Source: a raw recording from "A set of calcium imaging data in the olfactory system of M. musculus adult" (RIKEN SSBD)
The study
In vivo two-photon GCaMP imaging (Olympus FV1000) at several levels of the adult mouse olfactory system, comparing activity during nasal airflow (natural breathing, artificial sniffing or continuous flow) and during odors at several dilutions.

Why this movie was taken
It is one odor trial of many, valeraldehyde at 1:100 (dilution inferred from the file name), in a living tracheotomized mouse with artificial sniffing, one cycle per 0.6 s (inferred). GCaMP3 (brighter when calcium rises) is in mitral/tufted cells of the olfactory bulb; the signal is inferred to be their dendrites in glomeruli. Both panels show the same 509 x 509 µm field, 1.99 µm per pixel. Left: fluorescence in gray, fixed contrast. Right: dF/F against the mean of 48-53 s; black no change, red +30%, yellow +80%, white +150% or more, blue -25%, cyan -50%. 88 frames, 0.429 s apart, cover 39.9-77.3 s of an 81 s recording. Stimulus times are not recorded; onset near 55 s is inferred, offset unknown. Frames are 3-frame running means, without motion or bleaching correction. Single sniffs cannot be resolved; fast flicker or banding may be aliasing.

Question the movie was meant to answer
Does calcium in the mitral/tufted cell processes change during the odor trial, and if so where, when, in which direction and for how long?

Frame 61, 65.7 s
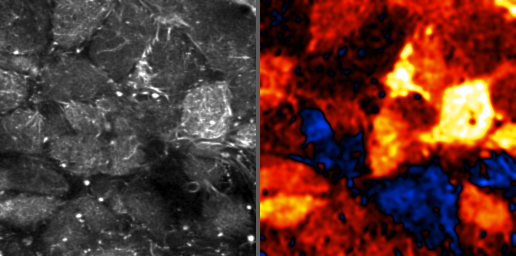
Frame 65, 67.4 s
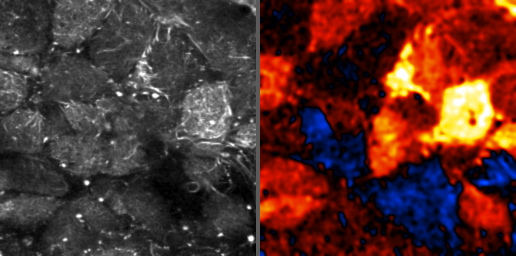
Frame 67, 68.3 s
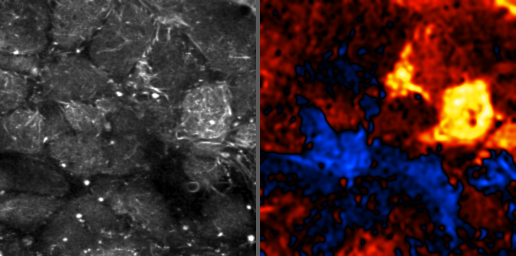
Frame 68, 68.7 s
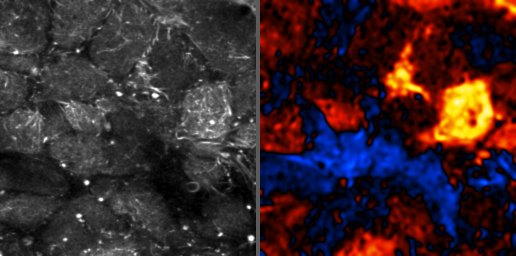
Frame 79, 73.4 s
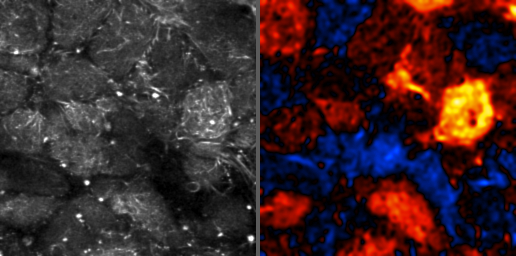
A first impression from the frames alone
After odor offset, many glomeruli show a sign-inverted afterimage: sustained responders undershoot, while those that had faded or were suppressed overshoot. Seen: late in the odor (65.7-67.4 s) the upper-left corner glomerulus and the left-side glomerulus beside the cluster have faded almost to reference, and after offset (69.6-71.7 s) both rise to roughly 20-30% above it. The glomerulus touching the corner one keeps about 25-35% excitation to the end of the odor and then goes below reference. The large upper-right glomerulus, the oval one below-left of the cluster and the dim territory beside the suppressed compartment follow the same excited-then-low course. The broad suppressed territory's core follows low-then-high. The notes describe rebounds and undershoots one by one but not this rule. Exceptions are clear: the fiber-rich glomerulus, bright processes and a lower-left responder stay positive, and the brightest compartment stays low. Inference: each glomerulus may carry a slow adapting variable (local inhibition, presynaptic GABA-B control or receptor adaptation) that tracks the late-odor state and is exposed at offset, like a sensory afterimage. It could mark stimulus removal for downstream circuits.

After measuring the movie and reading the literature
Odor-off swings are real, but no inversion rule
When the smell stops, some relay stations in a mouse's olfactory bulb drop below their resting level and others rise above it, in nearly the same pattern on three of three trials, but how active a station was late in the smell does not predict which way it goes.

The test that would settle the cause, an air-only trial or a changed odor duration, does not exist in this dataset. The test of the rule does, and it came out against it.

The first reader proposed that at odor offset sustained glomeruli undershoot while faded or suppressed ones overshoot. The individual events are real. At 67.4-67.8 s the corner's neighbour, upper-right, oval and dim units fall from excitation to 4-29% below reference within about 1.5 s, in three of three trials. The suppressed core rises from about -14% to between +47 and +78%, the corner glomerulus to +13 to +30%, over several seconds. The left-side overshoot is clear in one trial of three. The post-odor map repeats with r 0.88-0.98; drift is at most 0.6 pixel.

Late-odor activity does not predict the sign. Over 39 regions the late-post correlation is +0.14 to +0.23, and near zero without the strongest responders; 26 hand-placed discs agree. Of 14 discs excited late in every trial, six undershoot every time, five stay positive every time and three are mixed. Of 10 faded or suppressed discs, four overshoot every time. Removing exceptions by outcome gives rho -0.63 to -0.76, but shuffled data treated alike give about -0.54 to -0.62: the rule is largely a product of selection.

Some measurements cut the other way. A larger early peak, or more fading, goes with a lower post-odor level in all three trials (rho about -0.3 to -0.5). That leaves room for adaptation charged by the early response, but contradicts "faded units overshoot". The left-side glomerulus does follow the rule between trials; differences across regions do not. The corner glomerulus responded and faded in trial 1, barely responded in trials 2 and 3, and overshot each time, so its overshoot needs no prior excitation of its own.

What is seen is a reproducible, unit-specific post-odor pattern in one field. Release from inhibition, adaptation, lingering drive and a change of airflow at the valve are untested causes. The three-frame averaging cannot create values lasting seconds; the excerpt hides recovery after 77 s.

The idea is in print: PMC13066794, opened, reports anticorrelated ON and OFF activity in mouse mitral/tufted glomeruli as an "inverted odor afterimage" with similar mechanisms. OFF responses in the bulb are older (PMC3578271). Our angle, 44-56 degrees, does not show the published inversion (median 124), which in one field with one odor is a footnote. The source paper was not found or read.

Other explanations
1. Field-wide sign-inverted afterimage of late-odor state (first reader). For: 10 of 24 units follow it in all three trials, including most of those named. Against: 5 of 14 excited units stay positive in all three; rho not negative in 3 of 3 trials; exclusion mimicked by shuffling. About 0.1.
2. Partial inversion masked by persistent responders or out-of-focus light. For: dropping the strongest moves rho from weakly positive to zero; 20-cluster segmentation gave -0.23 in one trial; |late|<0.15 units lean to overshoot. Against: zero, not negative; trial-to-trial late and post differences +0.22/+0.05/+0.32 in regions (the last p 0.045, opposite to the rule) and +0.01/-0.20/+0.30 in discs. About 0.15; overlaps the best explanation.
3. Slow adaptation charged by the early peak, not the late level. For: negative peak-post and fade-post trends in 3 of 3 trials. Against: corner overshoots without a peak; exploratory. About 0.35 as a contributor.
4. Drift, focus, bleaching. Against: at most 0.6 px, neighbours move oppositely, sharp break, repeats. About 0.03.
5. Airflow or pressure change at valve switching. For: no stimulus or air-only record. Against: nothing decisive. About 0.15 as a contributor.
6. Odor residue or slow decay: can explain slowly falling positives, not undershoots or delayed rises.

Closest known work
Nearest: PMC13066794 (opened), iScience 2026, mice and locusts. Two-photon Thy1-GCaMP6f mitral/tufted glomeruli; ON and OFF dF/F vectors anticorrelated (median angle 123.8 deg), called an inverted odor afterimage; release from inhibition, adaptation and feedback proposed. Same: cell type, level, idea and wording. Differs: other odors, 5-s odor, 73-318 glomeruli per session. Here the raw late-post angle is 44-56 deg, 68-75 deg without the strongest responders. Left as new: at most one field that does not show the inversion.
PMC3578271 (opened): juxtaglomerular OFF responses that follow stimulus duration; 2% of responding glomerular regions OFF, 11% inhibited. No undershoot rule in the passages read.
PMC8059884 (opened): diverse glutamate courses onto mitral/tufted dendrites, some slow to return; suppressed calcium nearly always with suppressed glutamate. Possible input-side account.
PMC6397952 (opened): mitral/tufted units sensitive to concentration increments or decrements.
PMC8127944 (opened): cites excitatory rebound after inhibition in tufted cells.
PMC5719977 (abstract excerpt only): mitral cells adapt to continuous odor.
Patterson et al. 2013 PNAS ("persist as an odor afterimage"): seen only in PMC13066794's reference list, not found by search, not read.

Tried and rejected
Late-post correlation on regions, on late<1, six cluster counts, tiles, hand discs with and without offset subtraction: no significant negative relation. The 30-cluster version was significantly positive in two trials over all regions (+0.42, +0.45, p 0.02). Exclusion of exceptions: largely reproduced by shuffling. Trial differences: not significantly negative. Time z-scoring gives 113-118 deg and rho -0.17 to -0.25, but a null with post replaced by pre-odor values gives 141-148 deg, so it is not evidence of inversion.
Processing: the 3-frame mean can blur the break by about 0.4 s either way but cannot make steady values over 70-74 s; no projection is involved; display clipping is about 0.1% of pixels. The excerpt ends at 77.3 s, so recovery is not seen. Subtracting an unknown detector offset would enlarge dF/F but not change its sign. Regions were defined from response time courses including post-odor frames; the discs and tiles answer this, though the discs were placed after the maps had been seen. Airflow, duration and drugs: not testable.

